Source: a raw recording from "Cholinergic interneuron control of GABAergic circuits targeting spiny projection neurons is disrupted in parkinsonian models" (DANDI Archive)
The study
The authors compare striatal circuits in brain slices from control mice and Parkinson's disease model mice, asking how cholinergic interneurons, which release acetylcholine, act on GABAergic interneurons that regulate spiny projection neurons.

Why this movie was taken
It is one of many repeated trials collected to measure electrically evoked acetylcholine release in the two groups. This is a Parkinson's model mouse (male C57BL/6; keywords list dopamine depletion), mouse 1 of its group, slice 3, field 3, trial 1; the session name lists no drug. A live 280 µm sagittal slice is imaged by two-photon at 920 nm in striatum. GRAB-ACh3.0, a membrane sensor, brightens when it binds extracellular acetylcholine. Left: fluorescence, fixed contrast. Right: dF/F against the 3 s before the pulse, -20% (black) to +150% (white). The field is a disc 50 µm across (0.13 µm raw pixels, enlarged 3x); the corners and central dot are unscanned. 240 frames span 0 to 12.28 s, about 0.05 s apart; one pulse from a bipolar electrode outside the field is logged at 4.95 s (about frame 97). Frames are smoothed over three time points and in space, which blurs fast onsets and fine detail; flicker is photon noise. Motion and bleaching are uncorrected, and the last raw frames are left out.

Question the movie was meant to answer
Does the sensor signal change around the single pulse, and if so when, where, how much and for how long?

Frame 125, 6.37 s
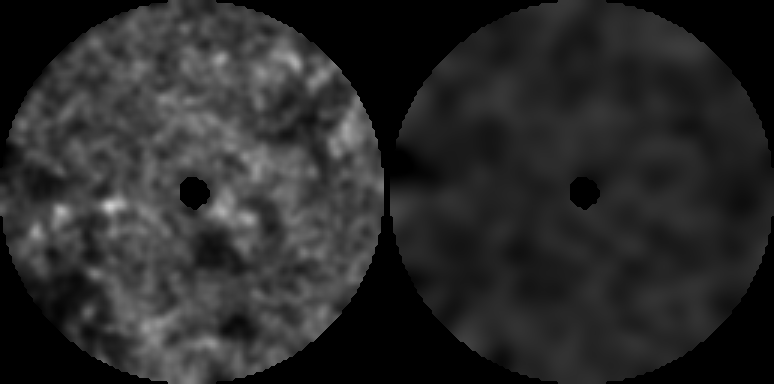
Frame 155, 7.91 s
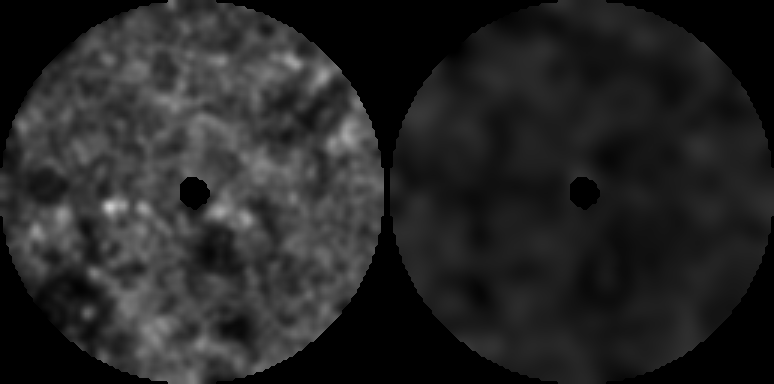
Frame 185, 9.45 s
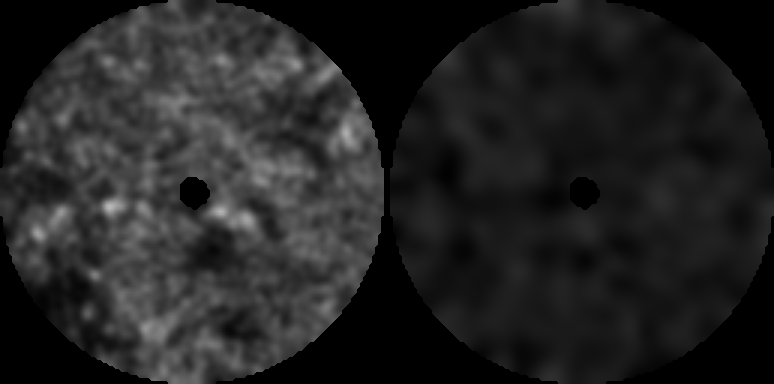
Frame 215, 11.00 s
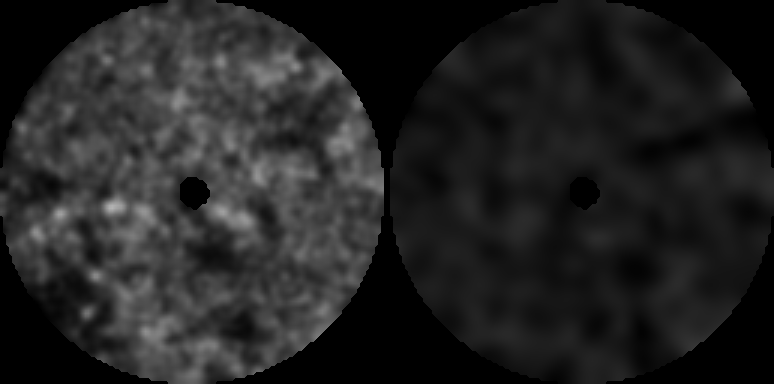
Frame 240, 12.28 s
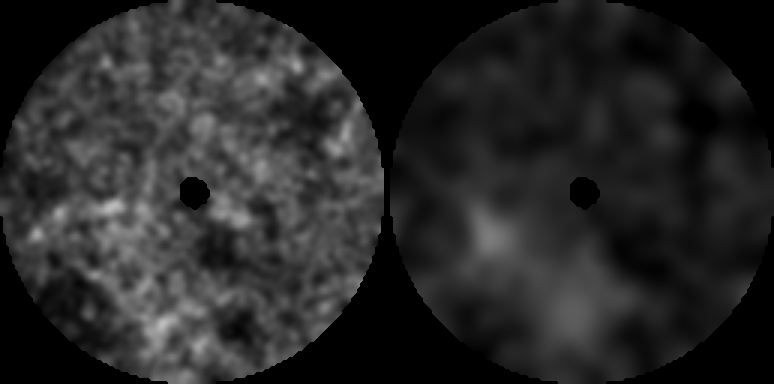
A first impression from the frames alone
Unprompted, regionally confined acetylcholine release with two foci rising together 7.2 s after the pulse. Seen: GRAB-ACh3.0 is flat to 12.13 s, then over three frames a patch about 25 µm long reaches about 60% at one focus and 35-40% at the other, while the upper field stays near baseline. The focal peak is about two-thirds of the evoked response. Raw fluorescence rises too and landmarks hold still. Established: cholinergic interneurons fire spontaneously in slices. Inference: an action potential invaded branches of one or a few interneurons, giving a view of a unitary release territory. Its patchiness contrasts with the field-wide evoked response. The decay was not recorded.

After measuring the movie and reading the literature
Unprompted local acetylcholine-sensor flash in a striatal slice
In one of six recordings, seven seconds after the only electrical pulse, a part of a mouse striatal slice about 25 µm long lit up with an acetylcholine sensor while the rest stayed dark, but the clip ends before it fades and its cause was not tested.

The main limit comes first: nothing here tests the cause. There is no blocker, receptor-dead sensor, paired recording or unstimulated recording, and the one strong event is cut off before it fades.

What is seen is solid. The pulse at 4.95 s lifts sensor signal across nearly the whole 50 µm disc, and it falls back within about a second. The field is then quiet until the last three frames, when a patch in the lower left brightens at two foci 14.6 µm apart, to about 66% and 43% in the raw panel, while the upper and right field stay flat. The area above +20% is 225 µm², somewhat widened by spatial smoothing. The foci are 16 and 13.6 SD events, against 5.4 SD for the largest negative excursion. Drift is at most 0.04 µm and nothing saturates. Raw frames continue after the clip. Temporal smoothing makes the onset look gradual: the underlying change is close to a one-frame step held for two frames, and a single bright frame does not fit. The pulse-evoked rise is nearly as fast.

Two weaker candidates occur elsewhere in the same movie. One at 5.8 s (8.7 SD) is probable, though slow local clearance of the evoked signal could mimic it. One at 6.9 s (6.3 SD) is tentative. Both fade in view. All three follow the pulse, which a uniform rate would give about one time in five, so a link to the pulse is neither shown nor excluded.

The strong event does not repeat: 0 of 5 other movies, one of them a control. By area, all 20 injected copies exceeded every natural blip; by peak height the separation was poorer, and weak events would be missed. Groups cannot be compared.

The likeliest reading is spike-driven release from nearby axon branches of one or a few cholinergic interneurons, which are known to fire spontaneously in slices. The patch is far wider than the roughly 1 µm spread cited for single sites, so many sites must have acted together. The rarity of such events counts somewhat against ordinary tonic firing. A single-cell territory is not shown.

The source paper averages trials and reports evoked amplitude; I found no mention of such events, though figures were unavailable. The nearest paper opened, PMC10611775, found that single interneurons in slices reliably release acetylcholine detected by this sensor, and saw spontaneous local dopamine events. What remains new is one view of a patchy, apparently spontaneous acetylcholine footprint: a lead, not a result.

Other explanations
1. Release delayed by or dependent on the pulse (rebound or asynchronous), about 12%. For: three of three candidates follow the pulse. Against: 7.2 s is long after the evoked signal has gone; under a uniform rate the split has about a 20% chance (inference), so neither shown nor excluded.
2. Non-acetylcholine fluorescence (debris, autofluorescence, local pH), about 6%. For: step-like onset, no decay seen, no drug control. Against: diffuse rise of existing texture at two spots at once.
3. Light leak, scan or end-of-clip artefact, under 3%. For: it lies at the clip end. Against: sector shape, already in frames 238-239, 24 raw frames follow, and no other file has a large patch at its end.
4. Focus shift or movement, about 2%. Against: at most 0.04 µm drift in plane; axial shift judged only from stable landmarks.
5. Single-vesicle release, about 2%. Against: area far too large.
6. Photon noise, under 1% for the late event (16 vs 5.4 SD); more plausible for the 6.9 s candidate.

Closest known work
Nearest: PMC10611775 (opened by passages). Acute sagittal striatal slices, two-photon: repeated activation of one patched cholinergic interneuron reliably released acetylcholine seen with GRAB-ACh3.0 (its Supplementary Fig. 2b, not seen by me); local dopamine release events, some spontaneous, occurred in changing places at about 1 per minute. Same: slice, sensor, local release by single cells. Differs: the acetylcholine release was driven by a pipette and the spontaneous events were dopamine. Left as new: one direct view of the footprint of an apparently spontaneous acetylcholine event, not found in the passages read.
PMC8878708 (opened by passages): review and model; acetylcholine is short-range, and as of 2022 'no extensive study of the temporospatial profile' existed. Same: predicts local, transient patches. Differs: a model.
PMC12711930 (opened by passages): acetylcholine microdomains in quadrats of about 50 µm in behaving mice. Differs: task-driven, in vivo, coarser.
PMC11976267 and PMC13449880 (opened by passages): no matching event in the passages found.

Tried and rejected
- Smoothing or excerpting as the cause. The 1-2-1 filter spreads the onset over three frames but works in time only, so it cannot create a patch; spatial smoothing (1.2 raw px left, 3.5 right) widens the foci, so the areas are upper estimates. Two-photon imaging is one optical section, no projection, and this is a single trial, not an average. Cutting the clip at raw frame 241 hides the decay.
- Single bright raw frame: rejected by fit.
- Scan order: the evoked response shows a centre-to-rim onset gradient (inner rings 16%, outermost -2.5% in frame 96), which fits spiral scanning, not transmitter spread. The late patch is sectoral.
- Peak height as the sole test in other movies: replaced by area, because noise blips overlap the weakest injected copies.
- Last-frame candidate in rec_16208055: dim-pixel noise, not counted.
- Control versus depleted rates: not possible with one control movie.

